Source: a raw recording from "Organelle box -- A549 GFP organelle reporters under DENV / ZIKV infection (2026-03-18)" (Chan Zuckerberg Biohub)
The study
Live A549 human lung adenocarcinoma cells, each well carrying one GFP-tagged organelle marker, were imaged in 3D every 6 h on a spinning-disk confocal, uninfected or infected with Dengue or Zika virus. The collection allows organelles to be compared across these conditions over time.

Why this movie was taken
It is one of five uninfected control fields with this marker, for comparison with eight Dengue (well C3) and eight Zika (well D3) fields. Left: GFP-tagged VPS35 (retromer / endosomes), a maximum projection that may not span the full cell depth, shown with gamma 0.7; the brightest parts can saturate. Right: label-free phase, one plane, same field. No channel reports infection, and predicted nucleus and membrane channels are not shown. 0.353 µm per pixel. Four frames at 0, 6, 12 and 18 h after the first; filming began a few hours after virus was added to the infected wells. Two frames without cells in focus are black; the caption does not say which. Cells can move, divide or detach unseen between frames. Bleaching, drift and focus are uncorrected; fields of one well may overlap. It was not chosen for what it shows and may be uneventful.

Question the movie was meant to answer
In uninfected cells, how are the VPS35-GFP signal and cell appearance distributed, and do they differ between the usable frames?

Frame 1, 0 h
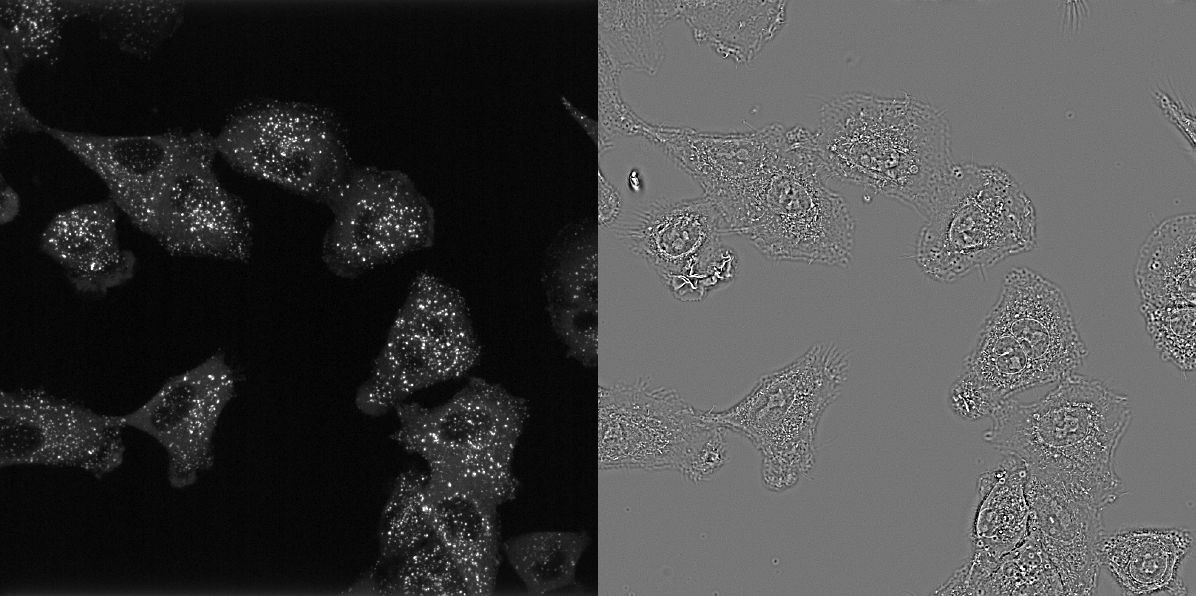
These A549 lung adenocarcinoma cells are running ordinary endosomal recycling. VPS35 is the scaffold of retromer, built with VPS26 and VPS29. In other cells, sorting nexins such as SNX3, together with RAB7, recruit it from the cytosol to endosomes, where it gathers receptors and transporters into tubules bound for the trans-Golgi network or plasma membrane, sparing them from lysosomal degradation. This uninfected field gives the baseline of endosome number, position and cell health against which Dengue or Zika effects can be judged.

At the start, VPS35-GFP sits in many discrete puncta, most likely retromer-coated endosomes, over a dimmer haze that fits an unbound cytosolic pool. Nuclei largely exclude it. Puncta spread through the cytoplasm, denser beside the nucleus in some cells, while the thin, spread margins hold haze but few puncta, probably because the lamella has little room for endosomes. Brightness and punctum density differ between cells, perhaps through tagged-protein level or cell thickness.

The cells are subconfluent and mostly well spread, with visible nuclei and nucleoli in phase. Fine peripheral fibres and a narrow bridge between two neighbours suggest active adhesion and movement; whether the bridge is a late division remnant or simple contact cannot be told from one frame.

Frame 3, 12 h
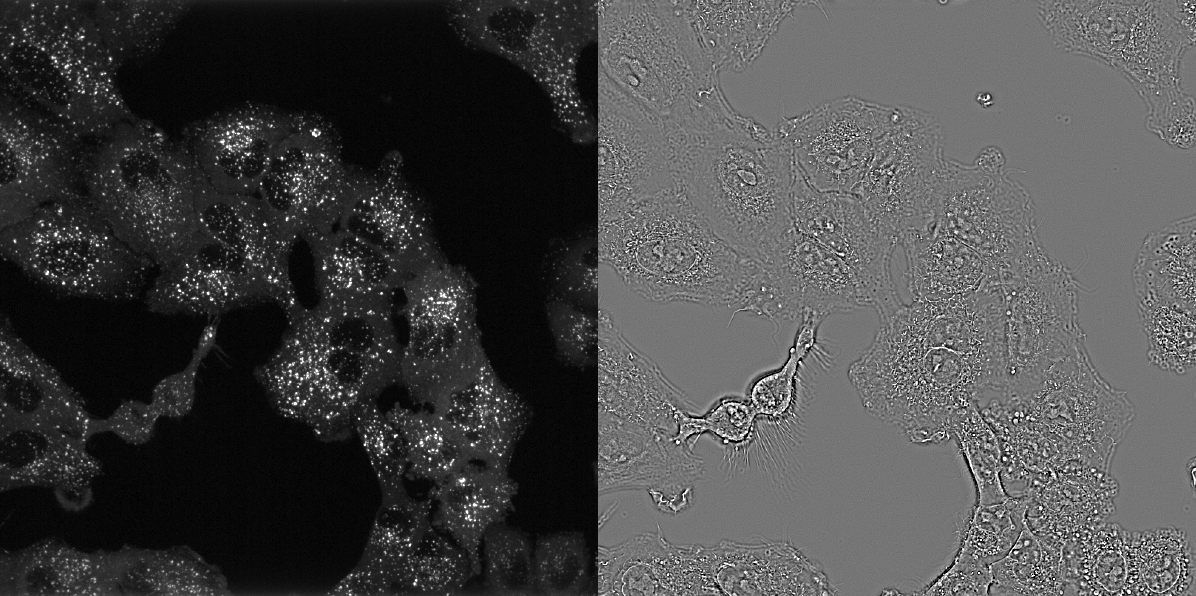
Over these 12 h the A549 cells have grown from small groups into larger islands, raising cover from about a third to over half of the field, but wide cell-free spaces remain between islands. Clearly visible nuclei rise from about 16 to 28, probably through both division and migration, since A549 cells typically double in about a day; the unseen interval prevents tracing most lineages. One division is likely: where one small cell with weak VPS35 stood alone at 0 h, two similar cells with equally weak signal now sit side by side, as daughters sharing their parent's tagged-protein level would.

Two rounded cells joined by a narrow neck, with fine fibres fanning from their edges, look like daughters late in division, still held by retraction fibres. Retracting interphase cells are an alternative. They keep VPS35 puncta over a haze at least as bright as their spread neighbours', with fewer of the brightest puncta. Retromer thus remains on endosomes, perhaps smaller or less loaded ones, though rounded cells may also extend beyond the projected depth.

Elsewhere several cells gather puncta on one side of the nucleus, possibly by dynein-driven transport toward the centrosome, while others keep them spread. Across the field, punctum number per cell area is unchanged (about 75 per 1000 µm²), so the retromer compartment grows in step with the cells. A large cell with two apposed nuclei, probably one already present at 0 h, lies at the island's inner edge.

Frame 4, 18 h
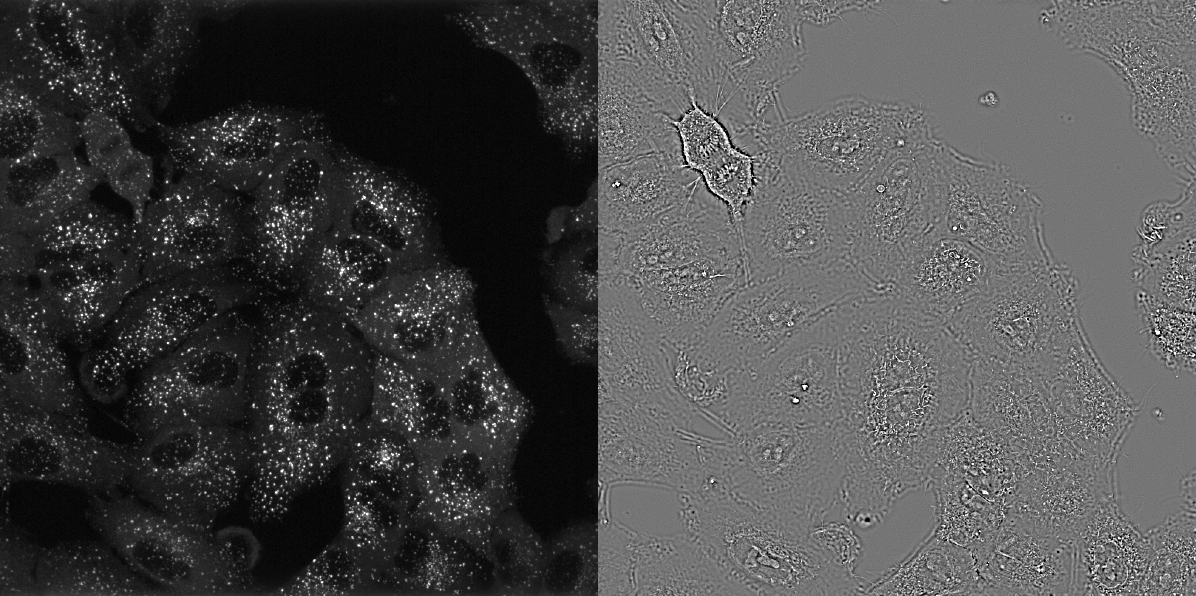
The A549 cells have filled about four fifths of the wide gap inside the island, while its bulging outer edge advanced by only about a micrometre along most of its length. Spreading and migration from facing margins probably did most of this, with some division. In other epithelial sheets, edges that curve around a gap advance faster than edges that bulge outward (PMC4510701), which would fit this difference. Crescent-shaped margins carrying VPS35 haze but few puncta look like lamellipodia or ruffles beside the remaining gaps.

Another cell is now in late anaphase or early telophase: two parallel bars that exclude VPS35, about 11 µm apart, are most likely its separating chromosomes, and its waist is only starting to narrow. It is therefore a different division from the 12 h pair, which was already pinched into two bodies and is no longer at its site. This cell's haze is slightly brighter than its neighbours', and puncta remain at ordinary density around both chromosome sets and across the middle, though few are very bright. Retromer-bearing endosomes therefore persist through this stage and are being shared between the daughters. In other cells, membrane recycling slows on entry to mitosis and resumes from anaphase onward (PMC2198941), so they may already be returning membrane to the surface.

Elsewhere retromer puncta keep the same density and apparent size as before. The cell with two adjacent nuclei has probably spread by about half, and its puncta have spread out with it, at slightly lower density.

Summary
Retromer, scaffolded by VPS35, is known from other cells to recover receptors and transporters from endosomes before they reach lysosomes. Here VPS35-GFP marks discrete puncta, most likely retromer-bearing endosomes, over a dimmer, probably cytosolic pool that nuclei largely exclude.

At 0 h the A549 cells are subconfluent, in small groups with free margins. By 12 h they form larger islands around wide open spaces, and clearly visible nuclei have risen from about 16 to 28. One weakly labelled cell has probably become two, and a rounded pair joined by a narrow neck is probably finishing division.

Between 12 and 18 h, cells fill about four fifths of the gap inside the island, probably mainly by spreading and migration, while the outer edge hardly moves. A second cell is dividing at 18 h, with two chromosome masses apart and its waist narrowing. Both dividing pairs keep VPS35 puncta, with fewer very bright ones, over a haze at least as bright as their neighbours'. The cells therefore appear to keep a punctate retromer compartment while they grow, spread, rearrange and divide.

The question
The movie answers for the three usable frames; the 6 h frame is black. At 0, 12 and 18 h, VPS35 is punctate, cytoplasmic and largely excluded from nuclei, and it varies between neighbouring cells. Puncta are densest close to nuclei. Their number per cell area (about 75, 77 and 73 per 1000 µm²), apparent size (about 0.7 µm, near what this image can resolve) and degree of clustering barely differ between frames, and they do not become measurably more perinuclear. Most cells are well spread, with visible nuclei and no widespread rounding or loss. What clearly differs is cell coverage: about 35, 56 and 74% of the field. Coverage also rises in three other uninfected fields of this well, with steady punctum density. Focus, bleaching and projection depth remain uncorrected. One well cannot define the full uninfected range, nor show any viral effect without the Dengue and Zika fields.

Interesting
1. Dividing cells at 12 and 18 h keep VPS35 puncta at ordinary density but have few very bright ones. Endosomes may become smaller or carry less retromer late in division, or the brightest may lie outside the projected depth. A round, probably mitotic cell in another uninfected field keeps many bright puncta, which argues against retromer leaving endosomes throughout mitosis. Fairly sure that puncta persist, unsure why the brightest are few. Test: image full-depth stacks every few minutes with DNA and early-endosome markers.

2. Cells filled most of the gap inside the island by 18 h while the outer edge barely advanced. The gap runs out of the field on one side, so it may not be fully enclosed. Edges curving around a gap may advance faster than bulging ones, as in other epithelia (PMC4510701), or local division and crowding may drive closure. Fairly sure of the difference, unsure of the mechanism. Test: track nuclei at short intervals, with division blocked or Rac inhibited.

3. A large cell with two apposed nuclei is probably the same one at 0, 12 and 18 h. If so, it held both nuclei throughout, its spread area roughly doubled, and its puncta rose from about 120 to 200, nearly in proportion. It may follow a cytokinesis that failed before filming, or be two overlapping cells. Moderate confidence. Test: label membranes, DNA and centrosomes, and compare punctum number per cell volume with mononucleate cells.

